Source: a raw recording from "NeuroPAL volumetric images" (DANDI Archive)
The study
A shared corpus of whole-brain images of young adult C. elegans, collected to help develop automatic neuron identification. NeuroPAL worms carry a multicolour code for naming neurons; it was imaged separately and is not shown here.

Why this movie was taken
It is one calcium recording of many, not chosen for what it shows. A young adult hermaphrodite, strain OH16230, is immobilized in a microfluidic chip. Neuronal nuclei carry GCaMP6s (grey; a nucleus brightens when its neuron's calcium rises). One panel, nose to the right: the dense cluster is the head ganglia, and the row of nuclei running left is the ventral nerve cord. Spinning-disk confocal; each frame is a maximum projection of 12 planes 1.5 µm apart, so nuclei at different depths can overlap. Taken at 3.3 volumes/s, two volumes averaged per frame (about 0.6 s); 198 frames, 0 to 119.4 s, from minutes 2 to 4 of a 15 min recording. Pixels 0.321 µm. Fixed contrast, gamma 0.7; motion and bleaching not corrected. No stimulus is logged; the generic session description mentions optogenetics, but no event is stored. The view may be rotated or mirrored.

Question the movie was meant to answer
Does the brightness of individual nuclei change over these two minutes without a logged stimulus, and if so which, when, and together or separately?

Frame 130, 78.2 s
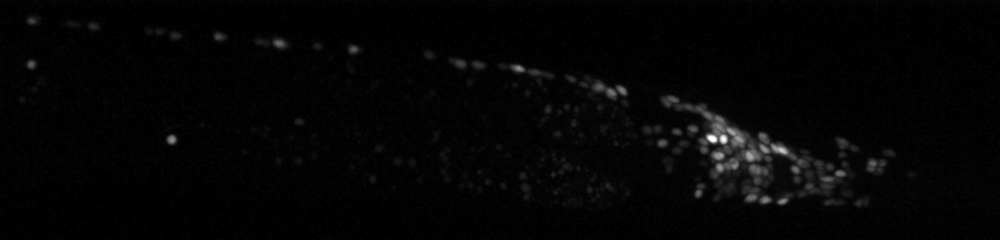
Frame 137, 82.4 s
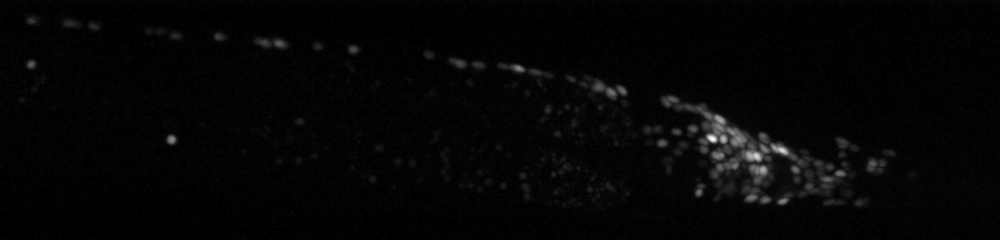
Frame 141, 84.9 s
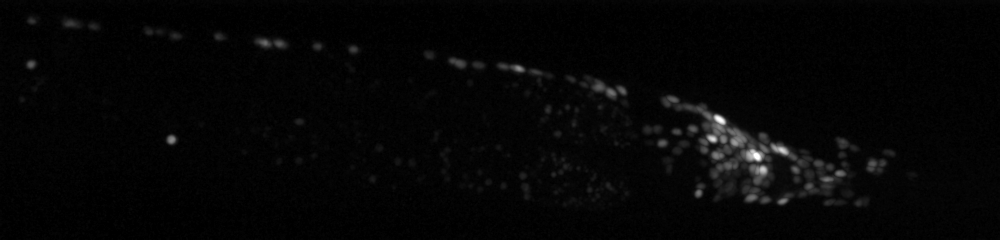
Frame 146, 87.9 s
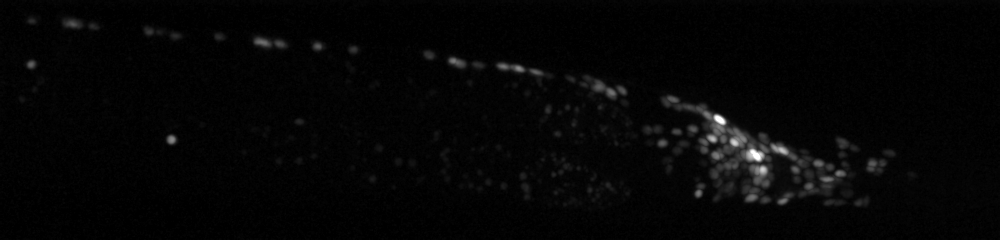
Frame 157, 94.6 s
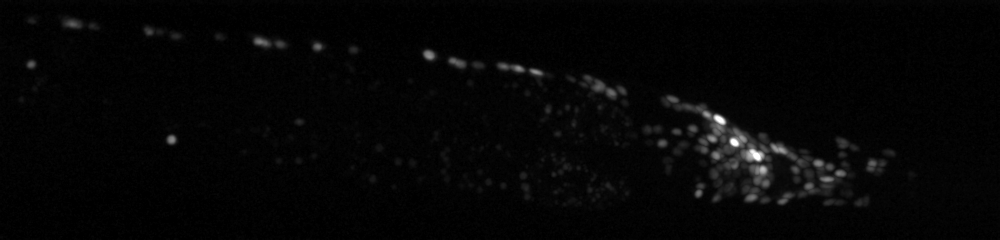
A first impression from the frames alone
The switch out of the long state unfolds as a 10 s graded sequence, unlike the near-synchronous switch into it. Seen: near 31 s the pair and several deep head neurons rise within about two seconds. From about 79 s the nearer pair cell falls first. Recovery then passes half-rise at about 82 s beside the gap, 84 s at the ventral edge, 86 s in most cord cells, 88 s in the formerly saturated neuron and 90 s in the last cord neuron. Established: circuits for opposed motor commands alternate in immobilized worms. Inference: entry may be regenerative (gap junctions, recurrent excitation), while exit is a staged release in which each opponent escapes inhibition at its own threshold. Clipping, baseline differences and slow nuclear GCaMP6s could exaggerate the spread.

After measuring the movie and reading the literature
Neurons return in stages after one long state
When one immobilized worm's nervous system left a 50-second activity state, 9 of 21 measurable silenced neurons began to return within about a second and the other 12 followed over the next five seconds or so, but this one event is only weakly different from the entry, and a second worm showed no such difference.

What speaks against the finding comes first. Measured by half-rise time, the long exit is no more spread than the long entry (6.4 against 5.8 s; 3.9 against 3.5 s in cells taking part in both episodes). The entry is not near-synchronous: only 5 of 19 rising cells reach half-brightness by 31.8 s, and the rest follow up to 40.8 s. Neither of two entry/exit pairs in the second worm shows the asymmetry. The needed tests, neuron names and many exits from the full 15 min, cannot be run here.

The staged return itself is seen. This immobilized worm alternates between two opposed sets of neurons. One set is bright at about 31-81 s while the other, with many cord cells, goes dark. Afterwards the dark cells reach half-brightness beside the gap at 82 s, at the ventral edge at 83.3 s, in most cord cells at 85.4-86.7 s, in the formerly saturated neuron at 87.4 s and in a late cord cell at 89.2 s (visible). First detectable onsets group: 9 of 21 unclipped cells at 80.6-81.8 s, 5 at 83.0-84.2 s, 7 at 86.1-87.3 s. Six cord cells start almost with the first head cells, so their late half-rise is largely a slow ramp; five cord cells then steepen at about 86 s.

One asymmetry survives, narrowly: spread of the 20% rise is 1.5 s at entry and 5.1 s at exit in matched cells (p 0.001, uncorrected; bootstrap interval just includes zero). It withstands leaving out any one cell, but with a noise-based onset p is 0.052. By contrast, the cells that switch off begin within about 1.1-1.3 s at either switch, so only the return is staggered.

Projection can hide dim head cells, clipping advances three exit cells, and averaging limits timing to 0.6 s. These could shift individual times, but isolated, unclipped cord cells start 5 s apart, and simulated indicator nonlinearity gives at most about 2 s of 20%-rise spread.

Cause is untested. A turn-like phase between reversal-like and forward-like states is compatible with published work (PMC7014571; PMC7338056) and with one transient neuron peaking after both exits, but the first risers stay bright. Ordinary variability is nearly as likely. Fixed release thresholds are not supported: exit order did not clearly repeat in this worm (rho 0.39, p 0.24), and one cord cell went from first to late, though fastest-rise times correlate (rho 0.59) and the second worm's order repeats (rho 0.64). The record reports no timing analysis; its paper could not be read. What is left as new is a single-event comparison.

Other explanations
1) Ordinary event-to-event and cell-to-cell variability, the contrast coming from choosing fast cells at entry: about 40%. FOR: half-rise spreads equal; noise-based onset p 0.052-0.107; no effect in the second worm; many comparisons. AGAINST: 20%-onset difference p 0.001-0.002, stable to leaving out any one cell.
2) Duration or depth of suppression delays recovery: about 10%. FOR: onset spread is largest after the 50 s state; x429 moves from first (floor about 0.23) to late (about 0.04). AGAINST: across cells latency does not follow floor depth (rho 0.02 and 0.23, n.s., n=24); one long episode.
3) Indicator, clipping or overlap: about 5% as sole cause. FOR: maximum projection can hide a dim riser beneath a bright neighbour in the head; clipping of 3 of 24 exit cells advances their half-rise; averaging limits timing to 0.6 s; many cord half-rise delays are ramps. AGAINST: isolated unclipped cord cells start at 81.2 s (x259) and 86.1 s (x429); a rough simulation of a common onset gives 20%-rise spread of at most 2.0 s (95th percentile) against 5.1 s measured.

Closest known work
Nearest opened: PMC7014571 (passages). Same: immobilized whole-nervous-system imaging, command cycle reaching the ventral cord, AVA fall labelled post-reversal turn and coupled to SMDV/SMDD rise. Differs: passages read do not compare onset spread at entries and exits. Left as new: only that numerical comparison, in one event, not repeated in the second worm.
PMC7338056 (opened in passages): reversals end directly or through a turn; feedforward excitation plus mutual inhibition with variable timing. Differs: few neurons, behaviour-linked.
PMC13246447 (opened in passages): stereotyped neural sequence during reorientations; AVB, RIB, RID activate as forward movement begins, RME rises through runs. Differs: freely moving.
PMC6624016 (opened in passages): variable activation of individual neurons across animals with conserved global dynamics; no onset-spread comparison seen.
PMC13661047 (opened in passages): anticorrelated AVA/RME and faster SMDD/SMDV in chip-held worms.
Kato et al. 2015 was not returned by a title search; I recall phase timing of reversal rises and falls there, a lead only.

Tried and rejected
Entry/exit asymmetry as a general rule: 0 of 2 pairs in the second worm; not by half-rise in the main movie's long episode. In the short episode half-rise spread differs only marginally (2.2 against 6.7 s, CI 0.1-5.9, Brown-Forsythe p 0.044, all unclipped cells; p 0.064 raw and 0.014 deconvolved in matched cells). Brown-Forsythe for the long episode's 15% onset p 0.089. Fixed exit order: not supported in the main movie by half-rise. Position gradient along the cord: none (rho 0.21, p 0.56, n=10). Floor depth: no relation. Clipping, drift, spliced frames: not the cause. Approximate deconvolution used tau 4.5 s, shorter than the measured median decays of 7-8.8 s. Entry order repeats more clearly across the two entries (half-rise rho 0.68, p 0.007, n=14; n=12 unclipped rho 0.45, p 0.15).

